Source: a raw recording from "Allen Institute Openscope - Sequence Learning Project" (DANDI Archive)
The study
Head-fixed mice on a running wheel passively watch three 2 s natural movie clips (A, B, C) while two-photon microscopy images four visual cortical areas at two depths each. Random-order sessions precede and follow training on the fixed sequence A-B-C. The project asks whether cortical neurons come to predict a learned sequence, and whether this is common to several areas.

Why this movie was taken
One of many recordings, not chosen for its content; random-order clips and grey screen, no earlier training on record. Awake female mouse 677038 (92 days, Cux2-CreERT2;Camk2a-tTA;Ai93), area PM, 271 µm deep, 23 min into the session; running speed 0 throughout. GCaMP6f in upper-layer excitatory neurons brightens when a cell fires. Left: fluorescence. Right: same field as dF/F against each pixel's median in this clip, 0% (black) to +45% (white), so steady brightness does not show. Flickering speckle is noise. 142 frames, 0 to 59.26 s, about 0.42 s apart, four raw frames averaged; 1.21 µm pixels; motion-corrected. Onsets every 2 s from -1.2 s (-=grey): C - B B A - A C B - - - - C C A - C - C B A B C B - - B B - C.

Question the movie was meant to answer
Which cells, if any, change in brightness, when, and does this relate to the clips or grey screen?

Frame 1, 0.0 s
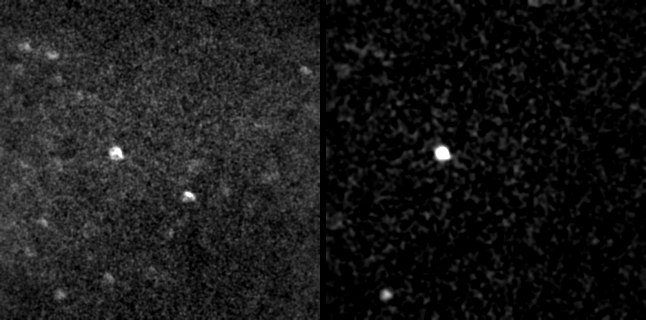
These are upper-layer excitatory neurons in PM, a higher visual area that receives much of its drive from primary visual cortex. When such a cell spikes, calcium enters through voltage-gated channels and binds GCaMP6f. The signal rises quickly but takes several hundred milliseconds to decay, so each 0.42 s frame reports recent spiking rather than single action potentials. In other recordings, upper-layer firing is sparse and natural movies drive small, selective subsets of cells. With the clips shuffled and no earlier training on record, this session can show which cells respond to A, B, C or grey before any sequence could be learned.

The mouse is stationary and about 1.2 s into clip C, and the network is mostly quiet. One soma left of the field centre is strongly active, saturating the dF/F scale, and a second, near the lower left edge, is moderately raised. The other very bright soma, close to the field centre, has no matching dF/F, so it is no brighter than its own median; it may be tonically active, rich in indicator or unhealthy. Most of the remaining dim somata are near baseline. Whether clip C drove the two active cells cannot be judged from one frame; spontaneous firing would look the same.

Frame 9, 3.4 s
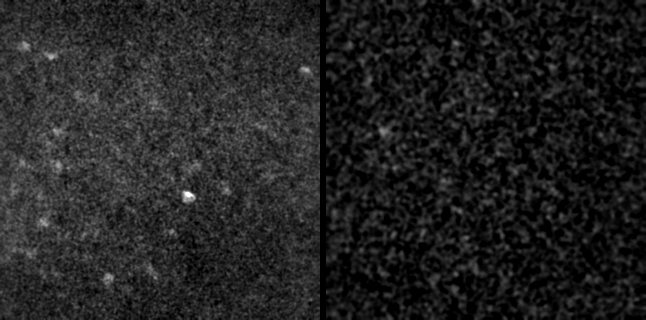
Both neurons that were active during clip C stopped firing, and their calcium was cleared. The strongly active soma had already dimmed to half by 0.4 s, before the clip ended at 0.8 s, and both were at baseline by 1.3 s, early in grey. This speed fits GCaMP6f releasing calcium as pumps and exchangers remove it, with little further spiking. The main burst therefore came at or before the first frame, and grey onset did not end it. At rest both cells almost vanish, as expected of GCaMP6f, which is dim without calcium; the steadily bright central soma has not changed.

During grey, one soma at the upper left was weakly raised from 0.8 to 2.1 s, and another at the lower left from 2.1 to 2.9 s, probably from a few spontaneous spikes. Clip B, now 0.6 s old, has recruited no strong response. The slight lift across the field, about 3%, includes poorly labelled tissue. Stray light from the screen would do this, as could diffuse neuropil activity.

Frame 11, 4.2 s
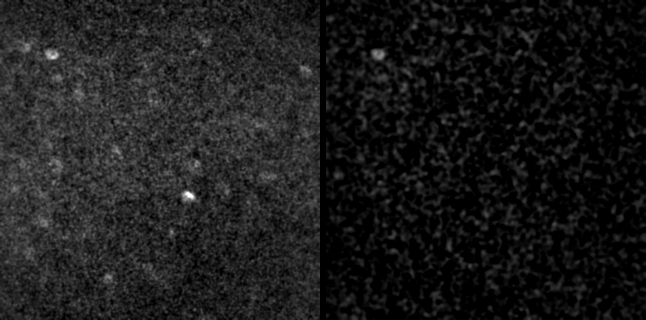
A single upper-left neuron has begun to fire about 1.4 s into clip B. Its soma was near baseline at 3.8 s and clearly raised at 4.2 s, so the spikes probably fell within or just before this last frame, since GCaMP6f rises quickly. The increase is moderate, below the top of the dF/F scale, which suggests a brief burst rather than sustained firing. The cell now shows a bright rim around a darker centre, as expected of GCaMP6f filling the cytoplasm but largely excluded from the nucleus.

The late onset would suit a neuron tuned to a particular moment in clip B rather than to its start, but a spontaneous burst would look the same. Clip B repeats at 4.8 s, so a response locked to that scene should return near 6.2 s. The rest of the population stays quiet, and the faint field-wide lift has faded, so it was no lasting response to clip B.

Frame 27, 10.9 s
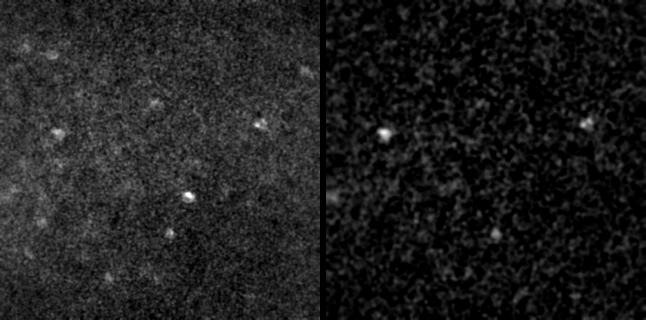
The PM network stays sparse, with firing passing between small groups of neurons, and the clip-locking test gives a partial pass. The upper-left neuron that fired late in the first clip B fires again at 5.9 s, 1.1 s into the repeat, and is fading by 6.3 s. That is a few tenths of a second earlier than before, so it may follow clip B loosely, or have burst twice by chance. A left-hand neuron below it also fires late in both B clips, strongly at 4.6 s and again from 6.3 s, saturating at 6.7 s.

Clip A, from 6.8 s, brings in a lower left-hand neuron, silent at 6.7 s, nearly saturated at 7.1 s and gone by 8.0 s. A right-hand neuron rises weakly at 7.6 s, and a neuron near the top fires strongly from 7.6 to 8.4 s. Grey then brings a soma below centre that is saturated by 9.2 s, 0.4 s after A ends, and has mostly decayed by 10.9 s, probably a spontaneous burst or an offset response.

The lower left-hand and right-hand neurons are active again at 10.9 s, when the second A has just begun. Both were silent at 10.5 s, so they have now fired near the start of two A clips.

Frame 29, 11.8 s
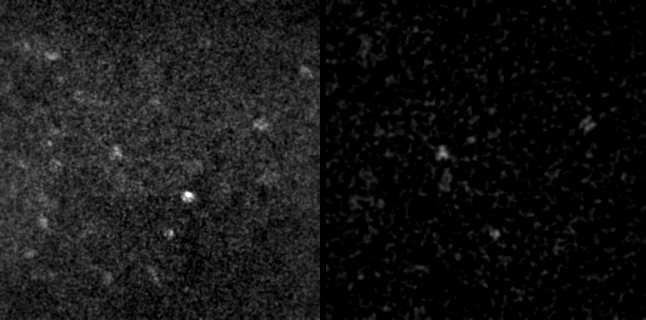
Two neurons that became active at the start of clip A fired more, then fell silent, repeating their course in the first A. The lower left-hand neuron and the right-hand neuron, already raised at 10.9 s, both brighten at 11.3 s, 0.5 s into A. Calcium was still entering, so some spikes fell within the clip. By 11.8 s the left cell is back at baseline and the right one is faint, so firing stopped abruptly and calcium was cleared within about half a second. The tissue stays in register, so the drop is not the cells leaving the focal plane.

In the first A the left cell was likewise bright 0.3 s after onset and silent by 1.2 s, and the right one rose weakly. This makes both good candidates for a brief response to the opening of clip A, though two presentations could still agree by chance. An upper-left neuron also flickers on at 11.3 s only.

The left-of-centre soma that was active in the opening C is newly raised at 11.8 s, moderately, so it is not silent in A. The below-centre cell stays weakly elevated about 2 s after its burst, probably through occasional further spikes.

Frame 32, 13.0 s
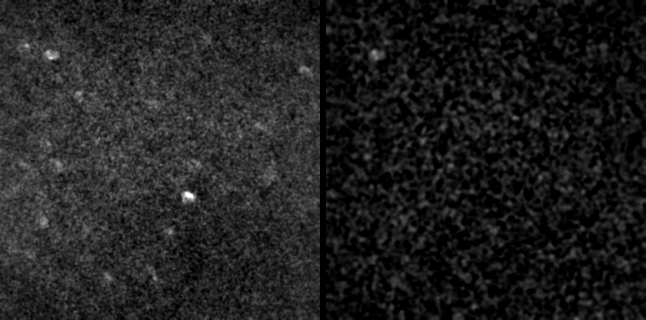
The active cells of late clip A fall silent, and another neuron fires as clip C begins. The left-of-centre soma, raised at 11.8 s, is weaker at 12.2 s and at baseline by 12.6 s, the course expected after a brief burst as calcium is cleared. The right-hand and below-centre cells also lose their remaining signal, leaving almost no clear somatic activity in the last second of A.

At 13.0 s, only 0.2 s into C, an upper-left neuron is moderately raised, having been at baseline at 12.6 s. It is probably the cell that fired late in the first B. An onset response is possible, but the averaged frame cannot place its spikes before or after the switch.

The whole field also lifts slightly at 13.0 s. Onset-driven neuropil could do this, but such an even rise fits a baseline or light-level shift equally well. The opening frame's two active cells were caught 1.2 s into C, so 14.0 s is the matching moment to check.

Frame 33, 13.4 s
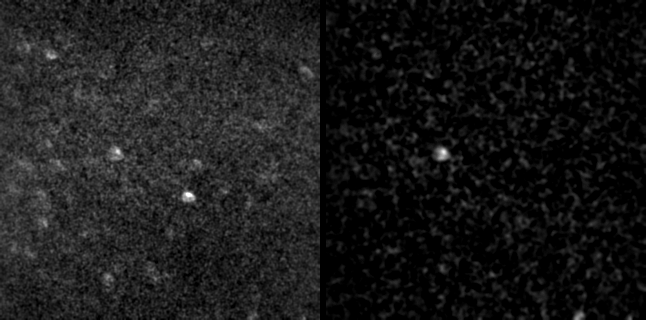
A left-of-centre neuron has started firing 0.6 s into clip C. Its soma was at baseline at 13.0 s and is now strongly raised, so most of its spikes probably fell within the last half second, after C began. It is the cell that was already saturated 1.2 s into the opening C. That makes it the best candidate so far for a clip C response, since an onset near 0.6 s would fit the earlier sighting. The evidence is still thin: the start of the first response was not recorded, and this soma was also moderately raised at 11.8 s, in clip A.

The upper-left neuron has faded almost to baseline, so its activity near C onset was brief. The opening frame's other active cell, near the lower left edge, shows no clear rise yet. A soma cut by the lower border is newly raised, probably from firing, as the tissue has not moved. The field-wide lift has gone, so it was no sustained response to C.

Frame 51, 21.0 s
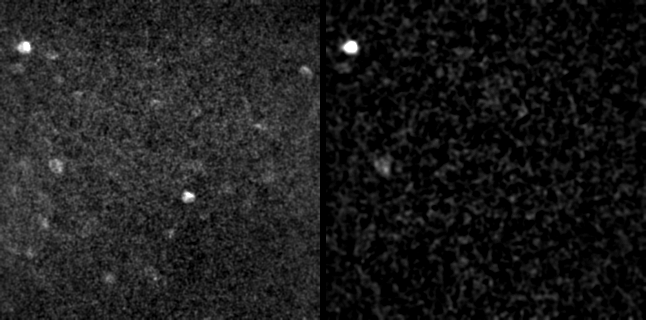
Clip C gains its best evidence yet, and grey then brings a strong burst of its own. The left-of-centre neuron, just starting at 13.4 s, peaks at 13.9 to 14.3 s near 80% dF/F, is already falling at 14.7 s and is at baseline by 15.6 s, so most of its spikes fell about 0.5 to 1.5 s into the clip. The neuron near the lower left edge is moderately raised with it from 13.9 to 14.7 s. These are the two cells that were active 1.2 s into the opening C, and both are up at that point again, so C may drive both. Clip B again recruits little.

Grey from 16.8 s stays nearly silent until a neuron in the upper-left corner rises at 19.3 s and saturates by 19.8 s. It is not the neighbour that faded at 13.4 s. Still saturated at 21.0 s, it probably fired a prolonged or repeated burst. Starting about 2.5 s after B ended, this looks spontaneous rather than an offset response. An upper-right neuron rises alongside it from 19.3 to 20.2 s; it is a different cell from the right-hand A candidate, which stays quiet. A left-hand cell rises moderately at 21.0 s.

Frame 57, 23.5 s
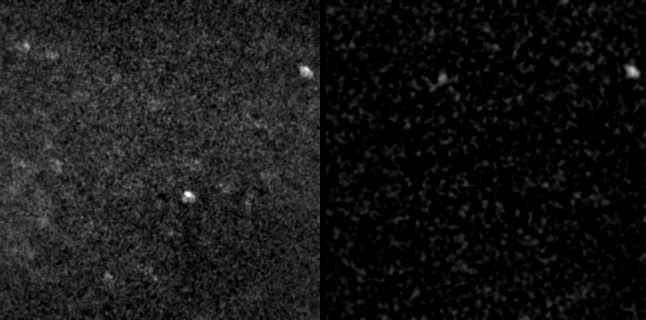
PM firing passes from one neuron to another while the screen stays grey, so ongoing activity explains this better than any clip. The upper-left corner neuron ends its long burst: its soma is still saturated at 21.4 s, drops to a moderate level by 21.9 s, lingers there until 22.7 s and is near baseline by 23.5 s. The slow tail probably reflects a few further spikes, or slow clearance of a large calcium load. The left-hand cell raised at 21.0 s is already at baseline by 21.4 s, so it fired briefly at most.

The upper-right neuron is faintly raised at 21.9 and 23.1 s, then clearly brighter at 23.5 s, suggesting scattered spikes followed by a stronger burst. Grey has lasted 6.7 s, and C is still 1.3 s away, so no clip can have triggered this rise directly. The right-hand A candidate, a separate cell, stays near baseline through these grey seconds. A small upper-left structure, perhaps a soma with a process, also rises weakly at 23.5 s.

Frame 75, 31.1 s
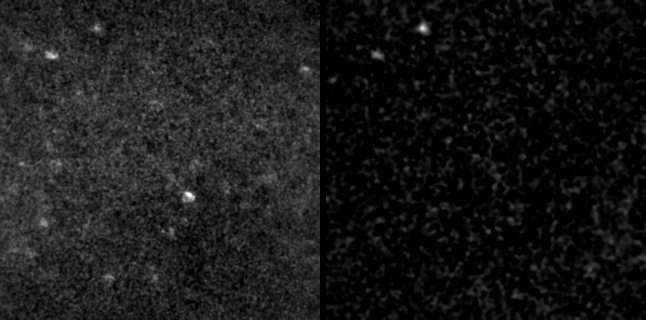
Clip C now drives one PM neuron repeatably, the first clip-locked response that survives testing. The left-of-centre neuron starts to rise at 25.6 s, 0.8 s into C, saturates at 26.1 s and is almost silent by 26.5 s. It stays at baseline 0.5 s into the repeat, then saturates at 27.7 and 28.2 s. The silent gap shows two separate bursts, not one slow decay. All four C presentations have recruited it, and each rise that could be seen began 0.5 to 0.9 s after onset, as expected of a response to one scene.

A lower-left neuron starts at 25.2 s and stays saturated through 27.7 s, fading until 29.8 s, so sustained firing explains it less specifically. The lower-left-edge neuron, partner of the C cell in the two earlier C clips, is raised from 25.6 to 26.9 s, but not clearly in the repeat.

The upper-right neuron's grey burst peaks at 24.4 s and is over by 26.1 s. Clip A, from 28.8 s, fails to recruit the lower left-hand or right-hand candidate. An upper-left neuron saturates instead, with a weak upper-centre soma, and has mostly faded in grey by 31.1 s, when a neighbour rises.

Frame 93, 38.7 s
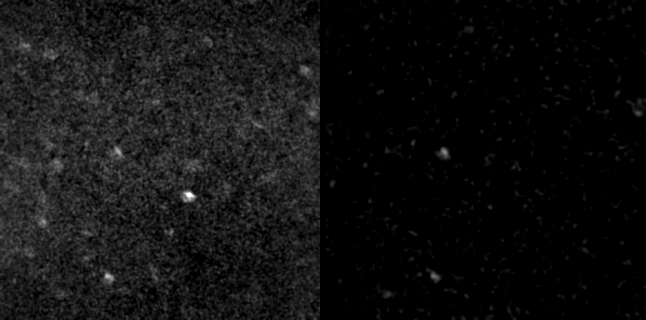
The left-of-centre neuron passes two more tests, and clip C has now recruited it in all six presentations. It is silent in grey, starts to rise 0.8 s into C at 33.6 s, saturates at 34.0 s and is already decaying at 34.9 s, just after C ends. In the next C it is still at baseline at 0.6 s, saturates at 37.8 and 38.2 s, about 1.0 to 1.4 s into the clip, and is fading at 38.7 s. The start of the response thus keeps to about 0.5 to 0.9 s after onset, so the same stretch of the clip probably drives it each time. C followed grey both times, so visual drive suffices, without a learned sequence. The whole field dims late in both C clips, poorly labelled tissue included, which probably reflects darker scenes sending less stray light rather than lost focus.

The lower-left-edge partner is weakly raised in the first of these clips and barely in the second, when the other lower-left neuron rises weakly instead. The upper-left neuron that was fading at 31.1 s saturates again by 32.4 s, still in grey, so its earlier burst in A need not have been A-driven.

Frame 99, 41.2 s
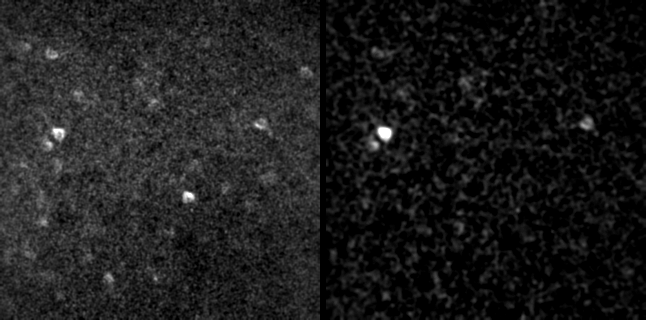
Clip A regains support as a driver of a small group of neurons. At 41.2 s, 0.4 s into A, the left-hand A candidate saturates from baseline one frame earlier, while an adjoining neuron just below it and the right-hand neuron are moderately raised. The candidate and the right-hand cell are the ones that fired early in the first two A clips, 0.1 to 0.5 s after onset. They were silent throughout the third A, so three of four presentations have recruited them. Neither has fired strongly in B, C or grey, which makes a response to the opening of A likely but not dependable. The adjoining neuron is a new member, with no clear early response in previous A clips.

The left-of-centre neuron is faint at 39.1 s and at baseline by 39.5 s, so its C-related firing did not carry into B. Clip B recruits almost no somata until 40.8 s, when two upper-left neurons rise moderately at the B-to-A switch, then largely fade by 41.2 s. Their spikes probably fell late in B, but one averaged frame cannot settle that.

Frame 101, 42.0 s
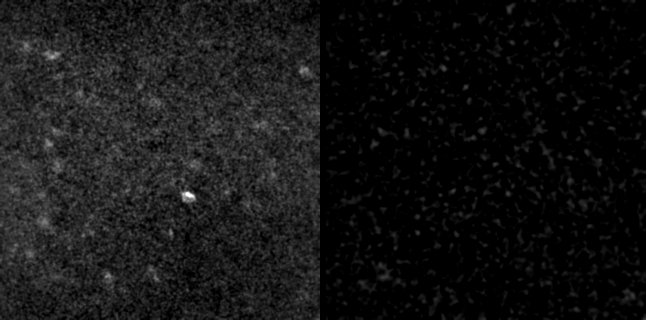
Clip A's small group fires briefly and is silent again well before the clip ends. The left-hand candidate, saturated at 41.2 s, drops to a moderate level by 41.6 s, when its adjoining neighbour has almost returned to baseline. The right-hand neuron stays moderately raised at 41.6 s, so it probably fired a little longer or later. By 42.0 s, 1.2 s into A, none of the three shows a clear signal. The second A followed a similar course: the left-hand candidate and the right-hand cell were bright at 0.5 s, then gone or faint by 1.0 s. This supports an early, transient response to the opening of A.

An upper-left neuron brightens slightly at 41.6 s and is almost silent by 42.0 s, so it was not finished after the B-to-A switch.

The whole field dims slightly at 42.0 s, as it did at this point of earlier A clips, so the dimming probably follows the clip, for example through stray screen light. The tissue stays sharp and in register, so the cells' silence is real rather than a loss of focus.

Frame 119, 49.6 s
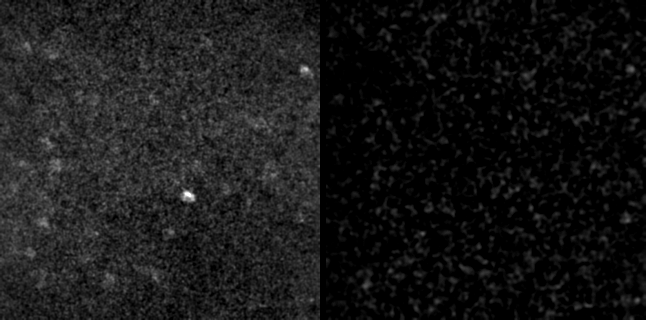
The left-of-centre PM neuron passes another test: its soma is at baseline 0.5 s into C, saturates at 45.8 s, 0.9 s in, and is only moderately raised 0.2 s into B at 47.1 s. It has answered all seven C clips. This one followed B, and earlier ones followed A, C or grey, so clip content explains the response better than the preceding clip.

The neuron adjoining the left-hand A candidate starts a second burst late in A, at 42.4 s, saturates just as B begins at 42.9 s and fades by 43.7 s. The A candidate itself stays silent in B, so its selectivity is untouched. An upper-left neuron is moderate at 43.3 s and saturated from 43.7 to 44.6 s, yet silent through the next B.

At 44.6 s a branching arbor about 100 µm across also fills with calcium on the right. It is only hinted at one frame earlier, and a faint hub remains at 45.0 s. These are probably dendrites of one excitatory neuron whose dim soma lies at the hub, brightened by a burst or dendritic spikes; a whole-field tissue shift would not light one arbor.

A neuron near the top rises weakly at 47.1 s. By 49.6 s, in grey, only the upper-right neuron and a right-edge spot are faintly raised.

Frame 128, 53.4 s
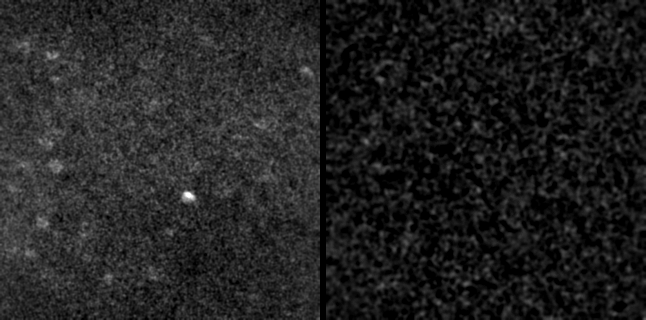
The upper-right PM neuron fires strongly while the screen stays grey, the second long grey period in which it has burst. Its soma climbs from faint at 49.6 s to about 40% dF/F at 50.4 s, dips at 50.9 s, rises again by 51.3 s and is near baseline by 51.7 s. The rebound means fresh calcium entry, so this was at least two bursts, and then firing largely stopped about 1.1 s before clip B began at 52.8 s. With its bursts between 19 and 25 s, this could be spontaneous activity or a preference for prolonged grey; two periods cannot separate these.

A thin structure at the right edge rises faintly at 51.3 s, possibly a neurite, while other somata stay near baseline.

Clip B has recruited no clear soma by 53.4 s. The field lifts about 3% then, 0.6 s into B, as it did at this point of earlier B clips. Poorly labelled tissue lifts as much as well-labelled tissue, so stray screen light is the likelier cause, although onset-driven neuropil activity is not excluded.

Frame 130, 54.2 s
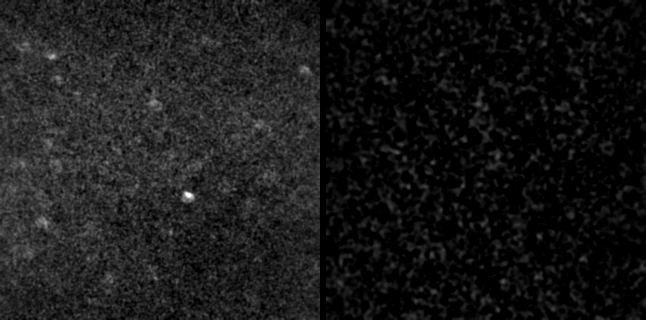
PM stays almost silent through the middle of clip B, adding to the evidence that B drives this population weakly and unreliably. The only candidate response is in an upper-centre neuron: its soma is weakly raised at 53.8 s, 1.0 s into B, and has nearly faded by 54.2 s. A small rise over a soma-sized patch, also visible in the fluorescence, would fit one or a few spikes. Seen clearly in only one frame, it is weak evidence; the B starting at 54.8 s offers a test near 55.8 s.

The upper-left neuron that fired late in the first two B clips shows no clear rise at the same point now, so its response to B is unreliable or its firing spontaneous.

The slight field-wide lift has gone by 54.2 s with B still playing, the same rise and fall seen in earlier B clips. It therefore follows the clip, most simply as stray light from brighter and darker scenes; a brief neuropil response remains possible.

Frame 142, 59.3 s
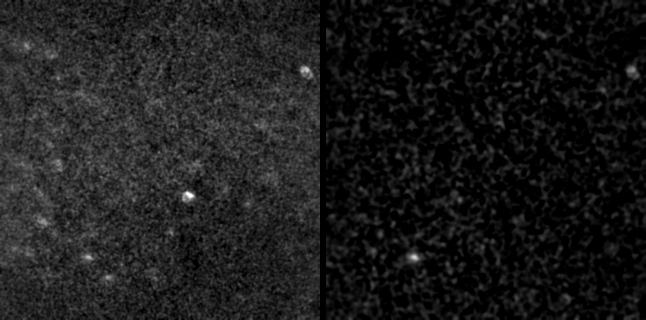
The upper-right PM neuron bursts in grey again, while the movie ends too early to retest the C response. Its soma is quiet at 57.2 s, strongly raised at 57.6 s, stays up through 58.8 s and is falling by 59.3 s, 0.4 s into C. Firing began within about 0.8 s of grey onset, so prolonged grey is not required. All three grey periods that followed clip B contained bursts of this cell, and none of the four that followed A or C did, yet its delay ranged from under 1 s to 2.5 s. Spontaneous firing therefore remains as plausible as grey preference.

The upper-centre neuron fails its test in the second B, near baseline at 55.9 s; a nearby soma rises weakly at 56.7 s instead. A lower-left neuron is weakly active late in both B clips, at 54.6 and from 56.3 s, as it was late in B at 40.3 and 48.3 s, which makes it a faint B candidate. It decays through grey, then brightens again at 58.8 s, before C begins. It is not the lower-left-edge cell that accompanied the C neuron.

The left-of-centre neuron is still silent, as at this point of other C clips, so an eighth response is untested. Seven of seven earlier C clips remain the movie's best clip-locked evidence.

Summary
Upper-layer excitatory neurons in PM fired sparsely while the mouse sat still. Each burst let in calcium that GCaMP6f reported as a soma brightening, usually gone within one to two seconds, so the active set kept changing. One left-of-centre neuron fired in every testable clip C, starting about 0.5-0.9 s after onset and peaking near 1.0-1.5 s (13.9, 26.1, 28.2, 34.0, 38.2 and 45.8 s; already active at 0 s). It was silent between the back-to-back C clips (27.3 s). A left-hand and a right-hand neuron fired together in the first half second or so of three of four A clips (7.1-7.6, 11.3, 41.2 s), but not the third. Clip B recruited few cells, inconsistently.

Grey did not silence PM: neurons saturated below centre at 9.2-9.7 s and in the upper-left corner at 19.8-21.4 s, and the upper-right neuron fired strongly near 24, 50-51 and 58 s. A faint brightening and dimming of the whole field repeats with each clip, including in poorly labelled tissue, so it is probably stray screen light, with neuropil not excluded.

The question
Partly answered. Many neurons change brightness. One is convincingly clip-related: the left-of-centre cell rises in all seven testable C clips, whether these follow A, B, C or grey. It is not purely C-selective, because it is moderately raised in one of four A clips (11.8 s). The eighth C is cut off at 0.4 s. The two A cells are the next best evidence, since neither fired strongly outside A; the neuron adjoining the left one bursts across the A-to-B switch (42.4-43.3 s) and is less selective. A lower-left-edge cell clearly joins four of seven C clips (0, 13.9, 25.6, 34.0 s). No reliable B cell emerged, though a lower-left soma is faintly active late in four of eight B clips. The upper-right neuron fired in all three grey periods that followed B and in none of the four that followed A or C, at variable delays, so grey preference and spontaneous firing remain unresolved. Few repeats and one minute limit all these claims. Silence is also uncertain: in V1 of this mouse line, with images degraded to typical population quality, only about 16% of single spikes and 24% of pairs were detected (PMC8060029).

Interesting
1. The C neuron's start is steady, within about 0.3 s across six clips, but its duration varies: nearly silent by 1.7 s at 26.5 s, yet still half up at 1.9 s at 14.7 s. The steady start is fairly certain; that one scene drives it, with gaze or brain state setting the length, is a guess. Many C repeats with eye and pupil tracking, plus scrambled frames, would test this.

2. An arbor about 100 µm across filled with calcium at 44.6 s, leaving only a faint hub by 45.0 s. The hub lies on a dim soma, so these are probably one neuron's dendrites during a burst or a dendritic spike. I am moderately sure of the single cell, but not of the mechanism. Fast multi-plane imaging of soma and dendrites together would separate the two.

3. The soma near the centre stays bright without clear transients, although its brightest part is clipped. It may overexpress GCaMP6f, be unhealthy, or fire tonically; the movie cannot choose. Signal in its nucleus, stability over days, and a targeted electrical recording would distinguish these.

